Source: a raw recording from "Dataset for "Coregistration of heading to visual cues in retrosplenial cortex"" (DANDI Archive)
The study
The authors image calcium activity in posterior dysgranular retrosplenial cortex, in local excitatory neurons or incoming axons, while an awake head-fixed mouse's heading changes relative to a surrounding round, air-floated chamber with visual cues on its wall. They ask how this cortex relates the sense of heading to visual landmarks.

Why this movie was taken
It is one of many recordings in the collection, not chosen for what it shows, and may be uneventful. Female mouse SKKS091 (TITL-GCaMP6s, Slc17a7-Cre) expresses GCaMP6s in excitatory neurons; brightening reports calcium rises from firing. A motor turns the chamber, wall and floor, around the mouse; the wall has one black cue on a noise pattern. This is the first rotation block, lit according to the protocol. Full turns end at 8.5, 16.9, 25.9, 34.9, 43.4 and 51.7 s; the cue's position is not recorded. One grey fluorescence panel, 1.36 µm per pixel (about 650 µm across). Excerpt: raw frames 123-722 of 1950, averaged in fours, 150 frames over 0-59.6 s (0.4 s apart, assuming 10 frames/s; the file states about 20). Cropped, lightly smoothed, fixed contrast. Sideways motion was corrected; focus shifts remain. The picture may be rotated or mirrored.

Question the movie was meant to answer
Does the activity of individual neurons vary with heading relative to the chamber, and does any pattern repeat from turn to turn?

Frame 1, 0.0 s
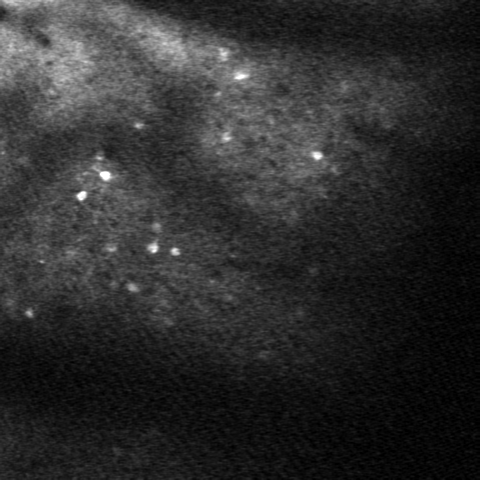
This is a patch of retrosplenial cortex in an awake mouse, where excitatory neurons carry GCaMP6s. When a neuron fires, calcium enters through voltage-gated channels and binds the sensor, which brightens within a few hundred milliseconds and fades over a second or more, so each transient outlasts the spikes behind it. In other work, retrosplenial cortex combines visual input with head-direction signals from the anterior thalamus, and some of its cells fire over a limited range of headings. Here the head stays fixed while the chamber turns, so vestibular signals of turning should be largely absent and the single cue is the main visual anchor. A heading-tuned cell should light up once per turn, at the same phase each time.

At this moment roughly a dozen compact sources, many about the size of a cell body, stand out from the rest. Two neighbouring cells are brightest, and one seems to have fine processes beside it. Most of the population is dim, merging into a haze of dendrites and axons pierced by small dark gaps, probably quiet somata or capillaries. Broad dark bands are probably vessel shadows or uneven optical access, so they do not map inactivity. One frame cannot separate firing from steadily high sensor levels or calcium; only cells that dim and brighten again will reveal activity.

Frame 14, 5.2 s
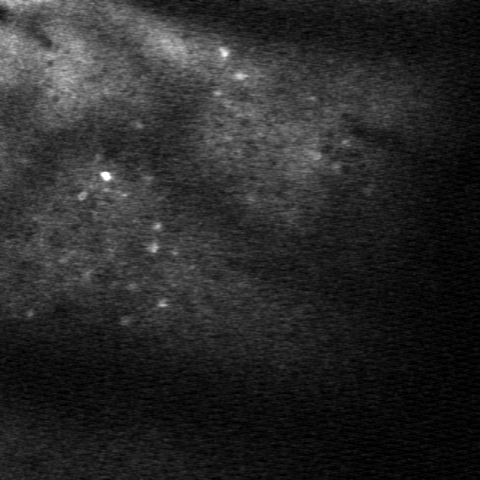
The active set of neurons is turning over as the chamber moves through a little over half of its first turn. The lower cell of the bright pair fades over about four seconds to a faint ring, the outline of a soma whose nucleus largely excludes the sensor. Its firing has probably tapered off while pumps clear the calcium. Its partner, some 40 µm away, stays bright, either through sustained firing or high resting fluorescence.

Several other cells also dim, including the isolated one in the central patch. Meanwhile a cell near the upper edge of the tissue brightens by 3.6 s, another below the lower cluster rises within the first seconds and then declines, and a few weaker ones appear around 4.4 s. Part of the final dimming is shared with the background, so it may be a focus or signal shift, but opposite changes in cells across the field point to individual firing. Heading could be driving this sequence, as could arousal or spontaneous activity; only repetition at the same phase will tell.

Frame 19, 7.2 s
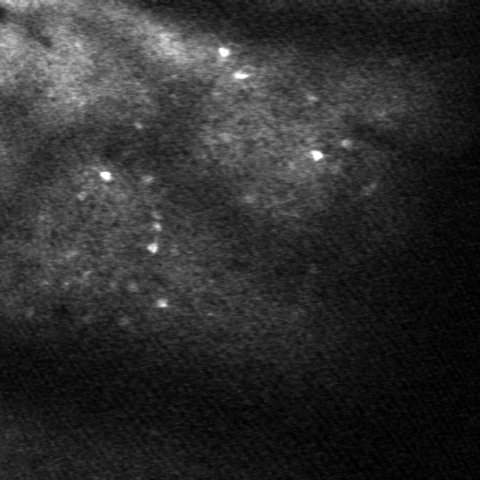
A neuron that had just fallen quiet fires again as the chamber completes the last part of its first turn. The cell near the far side of the central patch was among the brightest at 0.0 s and has faded to about a third of that level by 6.0 s; it then climbs within about a second to exceed its starting level. A rise that builds across successive frames suggests a burst or sustained train of spikes, adding calcium faster than pumps remove it.

The cell at the upper edge dims at 5.6-6.0 s, then recovers and exceeds its 5.2 s level, while its neighbour about 40 µm away brightens sooner and stays up. The lower cell of the vertical pair also strengthens modestly. The haze gains only about a tenth and the ring-shaped soma stays faint, so a general signal shift does not explain these rises. Nearby cells follow different time courses, probably because they receive different inputs. The far-side cell is a candidate for heading tuning, but it was also bright as the turn began, so its active range could span the turn boundary. It needs to rise again near 15 s, the same phase of the second turn.

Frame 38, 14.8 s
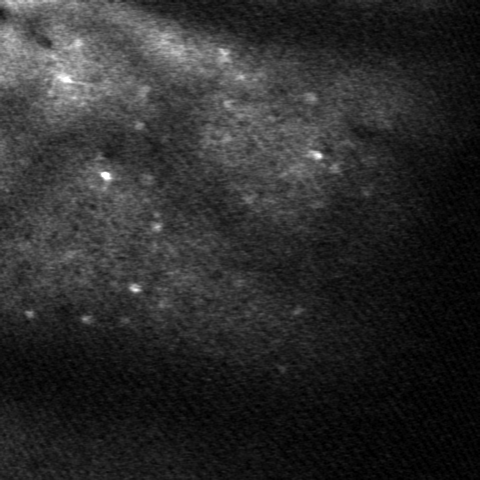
The ensemble keeps changing across the turn boundary, and the candidate heading cell from the last note now looks less convincing. Instead of switching off as the chamber moves on, it stays bright from 7.2 to 13.6 s, most of a full turn, then weakens by 14.8 s. At the equivalent phase of the first turn, about 6.4 s, it was rising. Firing over a narrow range of headings would not explain that; a slow state such as arousal, or broad visual drive, might.

The two upper-edge cells fade after about 9.6 s, and the lower cell of the vertical pair is already faint by 11.2 s, so their firing has probably fallen. Others take over: a cell near the lower cluster brightens by 13.6 s, and one in the upper bright patch ends the interval with a process visible. Some dimming after 13.6 s is shared and may be focus, but these opposing changes are not. The long-bright partner cell hardly varies, so its high resting signal remains plausible.

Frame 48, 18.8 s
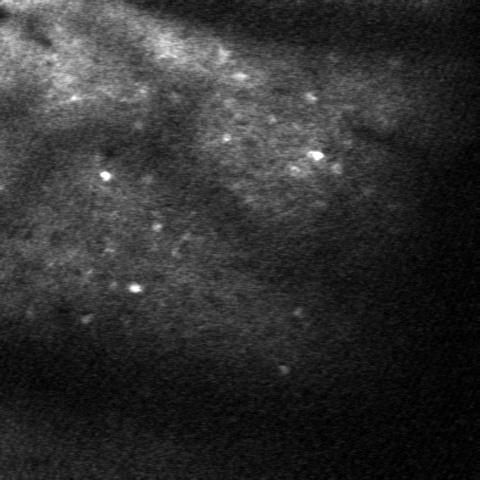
The population changes membership again as the second turn ends and the third begins, but the evidence for repetition is weak. The far-side cell's dip at 14.8 s was shallow, about a quarter below its plateau, and it recovers by 16.0-16.8 s. In the first turn it rose at a similar phase from a much lower level, so this small recovery is poor evidence for a heading response; it is still bright at 18.8 s and has now been active for more than a full turn. One of the upper-edge pair brightens at 15.6-16.4 s and then fades; the pair was active late in the first turn too. Two turns cannot exclude coincidence.

A cell inside the central patch emerges by 17.2-17.6 s and peaks near 18.0 s, probably after a short burst, while the process-bearing cell in the upper patch fades. The cell near the lower cluster strengthens. By 18.8 s, cells beside the far-side cell brighten a little, perhaps through shared input, although the haze also rises by about a tenth. Fine interference around 16-17 s makes the faintest cells unreliable.

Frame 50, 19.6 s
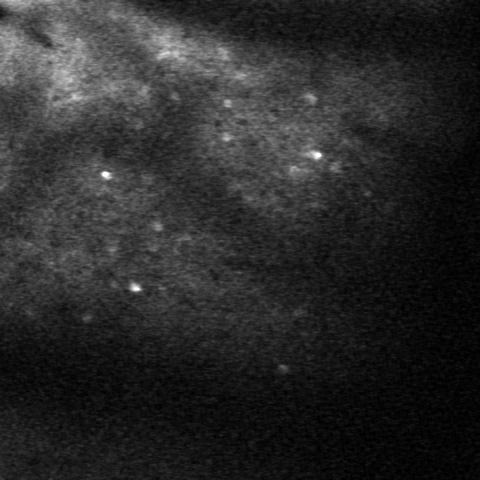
Little in this 0.8 s can be read as a change in firing, because the whole field dims together about a third of the way into the third turn. The haze loses about 13% between 18.8 and 19.6 s, and the dark bands that hold few cells dim too. The far-side cell weakens slightly but stays among the brightest, its two neighbours fade with it, and the bright cells in other patches lose signal too. The fine pattern of the haze keeps its detail, so a general loss of collected light explains this better than a shared drop in activity; a large depth shift looks unlikely, though a small one as the mouse moved is not excluded.

One upper-edge cell loses about two fifths of its signal, quick for calcium clearance and GCaMP6s decay alone. Against the trend, a compact cell in the near part of the central patch brightens slightly at 19.6 s, hardly beyond its usual fluctuation. The neighbours' joint rise at 18.8 s came with a field-wide brightening, so it is weak evidence for shared input.

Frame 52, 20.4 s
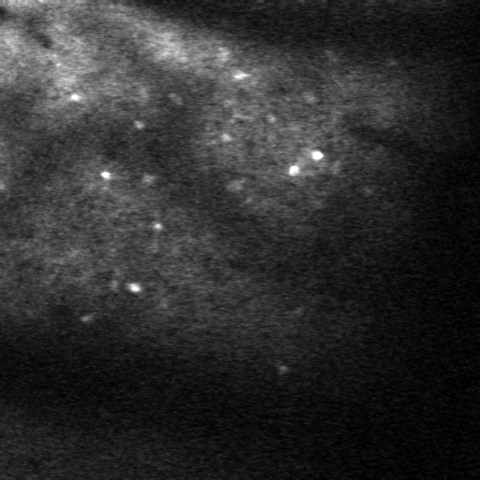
Several neurons brighten within 0.8 s, about 40% of the way through the third turn, and at least one is probably firing afresh. A neighbour of the far-side cell, roughly 40 µm away, climbs from a faint smudge through 20.0 s to one of the brightest somata at 20.4 s, a threefold rise, while the haze gains only about a tenth. Spikes are probably adding calcium faster than it is cleared. The far-side cell changes little and stays near its plateau. At this phase of the first turn (about 3.5 s) it was fading, at roughly half that level, which argues against simple heading tuning.

A cell in the upper bright patch rises by 20.0 s and an upper-edge cell only at 20.4 s, more than doubling. This staggering favours separate bursts, though the field-wide brightening at 20.4 s contributes. The compact central-patch cell that was slightly brighter at 19.6 s is back at its usual level 0.4 s later, so that change was probably only fluctuation.

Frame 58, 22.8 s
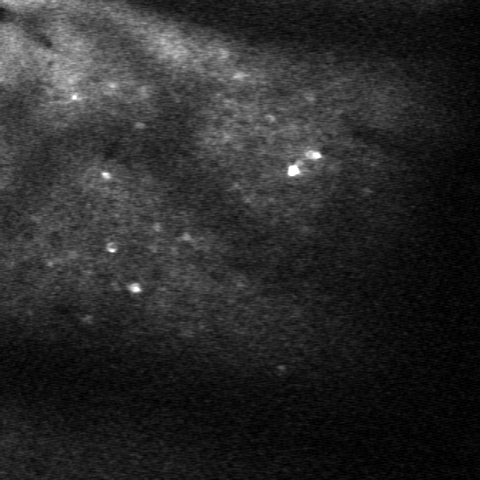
Activity narrows toward one cluster between about 40% and 68% of the third turn, while an isolated neuron fires elsewhere. That neuron, absent at 21.2 s, appears at 21.6 s as a bright ring of cytoplasm around a dark nucleus, then thins to a crescent by 22.8 s while keeping most of its signal. The rapid rise fits a burst; because the signal has lost only about a tenth after 1.2 s, further spikes or slow calcium clearance must be holding it up. A focus shift is less likely, since neighbouring cells keep their outlines. It began just over halfway through the turn, so a heading response should recur near 30.6 s.

The far-side cell and its recently recruited neighbour stay bright, the neighbour strengthening by 21.6 s, and weaker sources between them emerge from 21.2 s, perhaps neurons or processes sharing input. Yet the far-side cell was fading from half its plateau to near quiet over this part of the first turn, so reliable heading tuning still looks doubtful. A central-patch cell peaks at 20.8 s and then fades, and the upper-edge cell follows after 22.0 s; the late dimming is partly shared with the haze.

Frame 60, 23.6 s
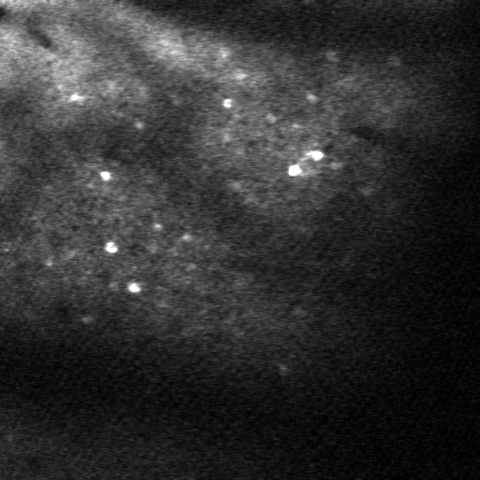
A neuron inside the central patch has probably just fired a burst, about three-quarters through the third turn. It is indistinguishable from the haze at 23.2 s, but by 23.6 s it is a bright cytoplasmic ring around a darker nucleus, a jump quick enough to suggest several closely spaced spikes. If heading drives it, it should fire again near 32.5 s.

The isolated ring-shaped neuron also recovers: still a crescent at 23.2 s, it fills out to an almost complete, brighter ring by 23.6 s. A second burst would explain this, and it would make the cell's activity span roughly half to three-quarters of the turn, broader than the single brief burst suggested earlier. The far-side cell and its neighbour stay bright, and a thin process near the neighbour, running between them, becomes clearer; this does not show that they are connected.

Several faint cells sharpen together at 23.6 s, so a small focus shift may exaggerate these rises.

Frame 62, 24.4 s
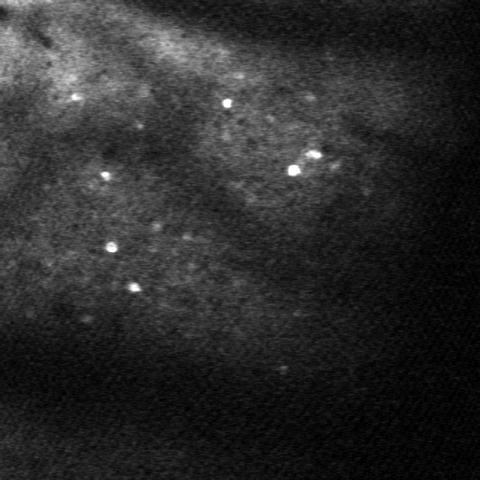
Two neurons hold high calcium as the third turn passes about 80%. The one that lit up inside the central patch strengthens by 24.0 s and is still high at 24.4 s, although the whole field dims by about 13% over this time. More spikes may have followed the first burst, but GCaMP6s rises and decays slowly enough to account for much of this plateau, so it does not measure how long the cell fired.

The isolated ring-shaped neuron peaks at 24.0 s, about half as bright again as at 23.2 s, and stays near that level. Renewed firing is the likeliest cause, extending its activity from about half to four fifths of the turn. In both neurons the dark nucleus becomes hard to see at 24.0 s, but the bright cytoplasm has then saturated the picture, so this need not mean that the plane moved.

The far-side cell and its neighbour both stay bright. Faint cells near the upper edge weaken and the process between the pair becomes harder to follow, in step with the shared dimming.

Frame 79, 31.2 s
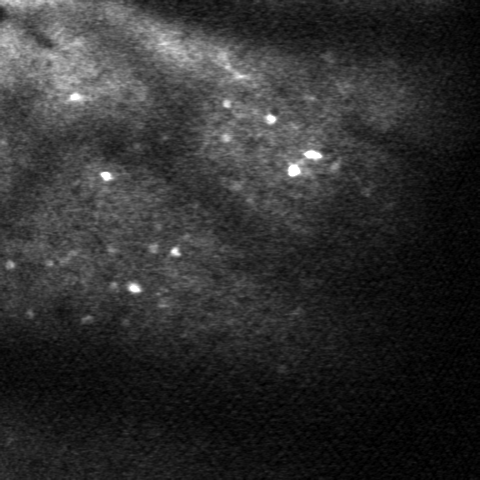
Neurons bright late in the third turn fall quiet, and several others become active almost together near the middle of the fourth. The isolated ring-shaped neuron dims from about 25 s and is nearly lost by 28.8 s. The central-patch neuron fades more slowly, keeping about half its signal at 28.8 s. Both declines fit firing that has stopped while calcium is cleared. The isolated neuron stays faint through 31.2 s, missing the recurrence expected near 30.6 s, which weakens the case for reliable heading tuning.

The far-side cell drops to about a third of its plateau by 28.0-28.8 s while its neighbour stays bright, so loss of focus alone is unlikely. Signal returns at 29.6 s first about 10 µm away, on the side facing the neighbour, and in the far-side cell itself by 30.4-31.2 s; a second soma touching it, or a thick process, could produce this. Between about 30.0 and 30.8 s a second central-patch neuron and one near the lower cluster brighten sharply, probably after fresh bursts. A thin neurite near the upper edge also emerges, so a small focus shift may contribute. Rises tied to heading should recur near 39 s.

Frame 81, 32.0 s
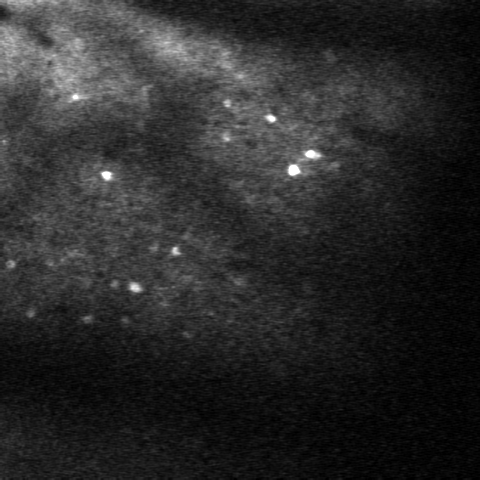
The active set established by 31.2 s persists as the chamber moves from about 59% to 69% of the fourth turn, with no convincing new recruit. The far-side pair remains strongly bright, the elongated cell losing about a fifth while its neighbour holds. Continued firing or calcium not yet cleared would both fit, since GCaMP6s outlasts the spikes over an interval this short.

Most other changes follow a dimming of the whole field by about a tenth. The neuron in the upper bright patch loses about a fifth of its signal by 32.0 s, as does the recent lower-cluster recruit, while the brightest lower-cluster cell loses slightly more and the central-patch recruit slightly less. The fine pattern of the haze does not change, so this looks like a general loss of signal, with at most small individual drops in firing hidden inside it.

The recruits of the previous interval stay well above their resting level, so their responses extend past two thirds of the turn. These frames do not test whether they repeat.

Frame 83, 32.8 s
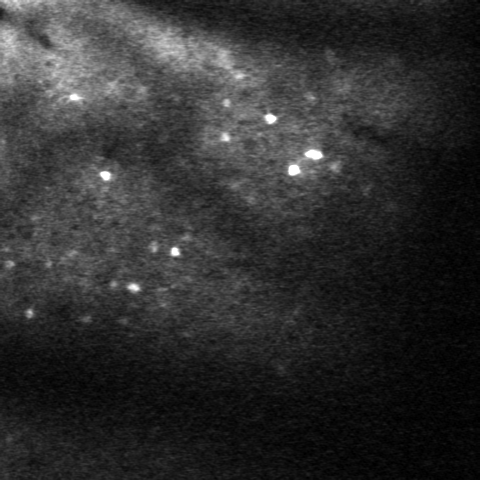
The active ensemble holds as the chamber passes from about 69% to 78% of the fourth turn, and several of its members strengthen. In the central patch, the recent recruit and the elongated far-side cell grow brighter and fuller, mostly by 32.4 s, then level off. Of the two brightest lower cells, the one nearer the central patch fills from a notched outline to a compact soma and gains about half its signal, while the other changes little.

The whole field brightens by about an eighth at the same time, which explains much of the central-patch gains and the partial recovery of the upper-patch neuron, beside which a fine process is again visible. It cannot explain the lower cell that gains half, so renewed firing there is probable.

Near 32.5 s, no dim central-patch neuron repeats the abrupt jump from haze to bright ring seen at 23.6 s; the cell that made that jump is still slowly losing signal. That weakens the case for reliable heading tuning in that cell, though one missed response does not exclude it.

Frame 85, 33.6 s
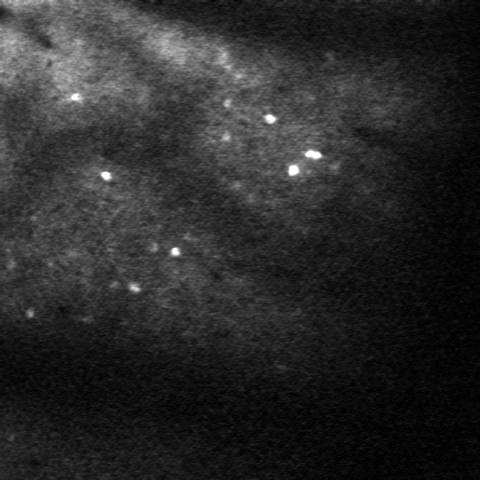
The same ensemble stays active as the chamber passes from about 78% to 87% of the fourth turn, with no clear new recruit. The central-patch neuron that brightened by 31.2 s is as bright 2.4 s later. A single brief burst should have faded noticeably by then, so further spikes probably sustain its calcium, although saturation of the brightest somata could hide a modest decline. Its signal now spans more than a third of a turn, so any heading tuning would be broad.

The elongated far-side source narrows into two lobes by 33.6 s. At roughly 22 µm long, it may be two touching somata, or one soma with a thick process; if two, their calcium signals have been mixed.

The whole field dims by about a tenth, and the fainter cells dim with it. One of the two bright lower cells loses about a quarter, more than the haze, while the other holds, so its firing has probably fallen. The haze keeps its fine pattern, which makes a depth shift an unnecessary explanation.

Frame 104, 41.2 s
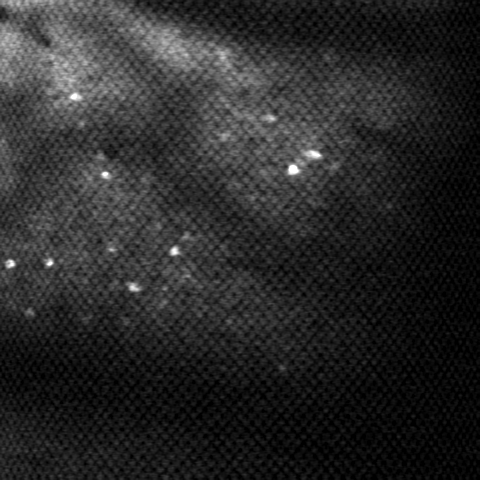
The lower patch recruits two neurons in sequence while one far-side neuron pauses. The far-side cell's neighbour, bright since 20.4 s, begins to dim at 34.8 s as the fifth turn begins, falls to a little over half its plateau by 36.8 s and is fully bright again by 38.8 s, about 46% of the turn. The elongated source beside it stays bright during the dip, then fades after the recovery, so a focus shift alone is unlikely. The neighbour also rose near 35-40% of the third turn, but it stayed bright through the whole fourth turn except for a slight dip near 27 s. A pause in otherwise sustained firing therefore fits better than a response to one heading.

The central-patch neuron recruited near 30 s fades to about half by 41.2 s with no new rise near 39 s. Two neurons about 50 µm apart in the lower patch fire in sequence, one rising at 37.6-38.4 s, the other at 40.0-40.8 s. Matching responses would fall near 46 and 48.5 s. The isolated ring-shaped neuron brightens weakly at 40.8 s, about a third of its earlier peak. Interference at 40-41 s makes the faintest cells unreliable.

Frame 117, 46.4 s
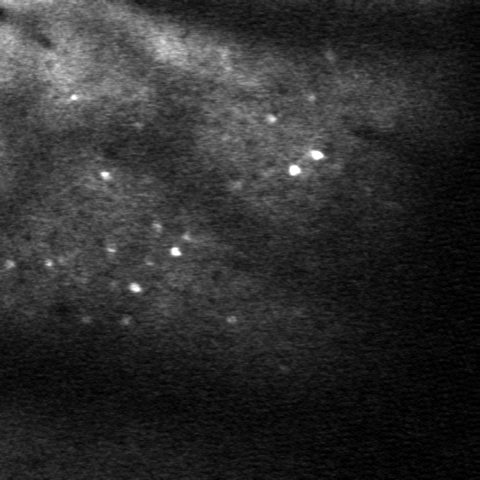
The far-side neighbour that paused early in the fifth turn does not pause now. It stays bright past the turn's end at 43.4 s and through to 46.4 s, about 35% of the sixth. It dipped at these phases one turn earlier but not in the fourth turn, so sustained firing tied to arousal or another slow state fits at least as well as heading.

The elongated source beside it does the opposite, fading to a faint, process-like streak by 45.6 s, then becoming a bright, compact soma by 46.4 s. Only the part farther from the neighbour returns, so the source has two parts that change separately, and a fresh burst probably reloads one of them with calcium. Its rise came around 70-85% of the first turn, so the timing does not follow heading. The haze brightens slightly at 46.4 s, which may sharpen the faint somata.

The central-patch neuron recruited near 30 s strengthens again around 44.4-44.8 s, early in its turn rather than near the middle. The two lower-patch neurons that fired in sequence have dimmed; the earlier shows no clear new rise near 46 s. The isolated ring-shaped neuron, weakly active until about 43 s, begins to brighten again at 46.4 s.

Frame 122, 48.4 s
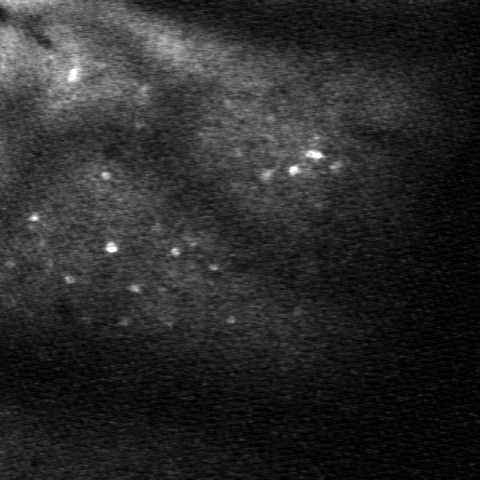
Fresh firing and tissue movement overlap as the chamber passes from about 35% to 61% of the sixth turn. The isolated ring-shaped neuron of the third turn fires strongly again: it starts to rise by 46.8 s and is bright by 47.2 s at the same place. Its rise begins at about 41% of the turn, against 53% in the third, so this is partial repetition, though it was silent at this phase of the fourth turn and only weakly active later in the fifth. The earlier neuron of the sequential pair fades instead, missing its expected return.

Around 47-48 s the fine pattern of the haze changes more than at any time before, and even dark bands with few cells brighten, as if the tissue moved in depth. Two other neurons, near the edge of the lower patch and in the upper patch, appear abruptly at 47.2 s with this change, so either a burst or arrival in focus could explain them. The initial pair's long-bright cell, steady apart from brief dips until now, loses about half its signal by 47.6 s; several lower-patch cells, a compact source about 37 µm from the upper recruit and the far-side neighbour also weaken. These losses need not mean reduced firing.

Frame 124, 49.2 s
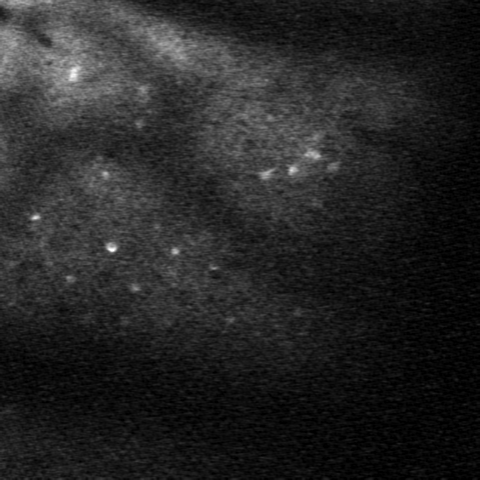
The population dims together as the chamber passes from about 61% to 70% of the sixth turn, and a change of depth explains this better than a shared stop in firing. At 48.8 s, fine straight neurites cross the central patch, and they are lost again by 49.2 s. The brightest lower-patch neuron changes from a nearly filled soma to a bright crescent around a dark nucleus, as expected if the imaging plane now cuts its nucleus, although falling calcium would also unmask the nucleus.

The far-side pair weakens in steps, the elongated partner most. Reduced firing may contribute, but GCaMP6s decay alone would probably be slower. The fainter neuron beside the pair, nearer the middle of the patch, largely holds its signal while a short process extending from it becomes clearer, probably also through the shift.

The later neuron of the fifth turn's sequence, expected near 48.5 s, stays dim. Like its earlier partner, it does not repeat at the same phase, although this dimming could hide a weak response.

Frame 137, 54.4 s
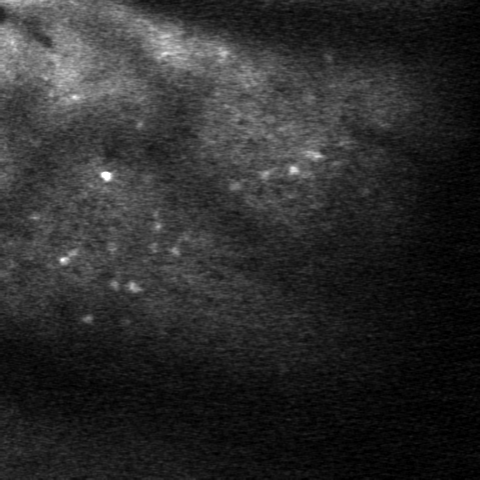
One familiar and one new lower-patch neuron become bright as the sixth turn ends and the seventh reaches about 27%. The crescent-shaped soma fades to a faint ring by 50.8 s and stays low. Its outline is still visible, so firing has probably fallen and calcium is being cleared, rather than the soma simply leaving focus.

The long-bright cell of the initial pair, about 100 µm away and dim since 47.2 s, begins to recover by 50.0 s, dips once, and is intensely bright from 52.0 to 54.4 s. The haze moves back toward its earlier pattern at about the same time, so a returning focus probably explains part of this, though a pause in firing is possible. A second cell, with a process beside it, is new: it is invisible at 50.0 s, emerges by 50.8 s and then holds, probably through repeated spikes. It has no earlier response at any phase.

The far-side pair dims by 50.8 s and partly recovers together at 54.4 s. The neighbour's timing resembles its dip two turns earlier, but the shared recovery, with faint cells sharpening too, makes a depth shift likely.

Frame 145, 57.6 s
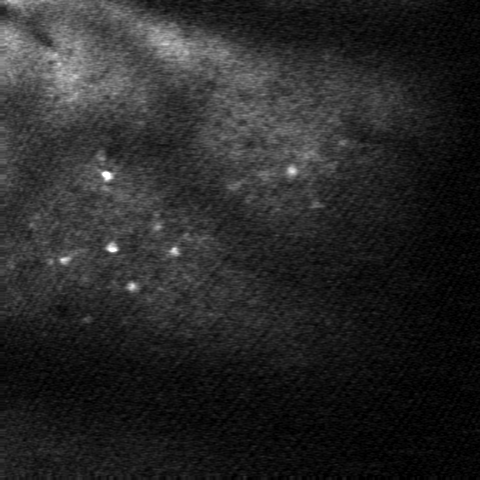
The isolated ring-shaped neuron is strongly recruited again near the middle of the seventh turn, its third strong bout. Its soma, a faint ring at 54.4 s, becomes clearer by 55.6 s, is bright by 56.0 s and holds through 57.6 s, around a dark nucleus. A burst followed by more spikes probably loads it with calcium. Its rise begins at about 45% of this turn, against 41% in the sixth and 53% in the third, and it lies at the same place each time. Only a weak response came in the fifth turn, later in phase, and none in the first, second or fourth, so it is the best heading candidate but an unreliable one.

Another neuron about 85 µm away strengthens earlier, by 54.8 s, peaks near 56.0 s, then weakens, so the two probably did not fire as one event.

At the far side, the elongated source fades while the neighbour recruited in the third turn stays bright until 56.4 s, then dims. Their divergence suggests separate firing, although loss of nearby faint somata means a small depth shift probably contributes.

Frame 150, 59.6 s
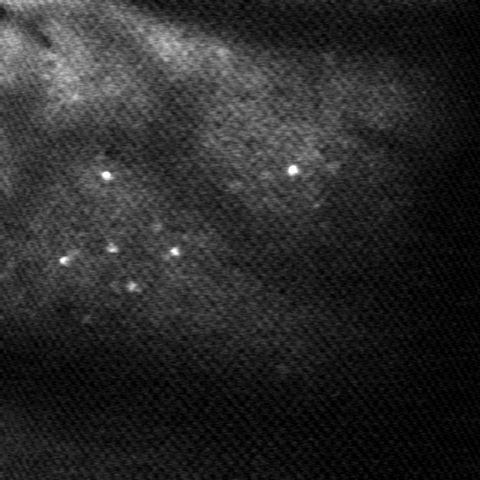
A far-side neuron regains calcium sharply as the chamber passes from about 70% to 90% of the seventh turn. The neighbour of the original far-side cell, at the same place since its first rise at 20.4 s, recovers from its dip by 58.0 s and stays very bright through 59.6 s, while the surrounding haze barely changes. A burst followed by more spikes probably explains this, although saturation could hide some decline. This rise comes at about 70% of the turn, whereas its earlier ones began near 30-35%, so a single preferred heading does not account for them.

The ring-shaped lower-patch neuron recruited by 56.0 s does the opposite, losing about a third of its signal after 58.0 s. Another cell about 85 µm away stays strong or strengthens, so firing has probably tapered off rather than focus alone changing. The ring neuron also faded over roughly the last third of the sixth turn. Both its rise and fall therefore repeat roughly between these two turns, making it a reasonable heading candidate, but its silence in several earlier turns leaves arousal or chance possible. No neuron has shown a consistent response every turn.

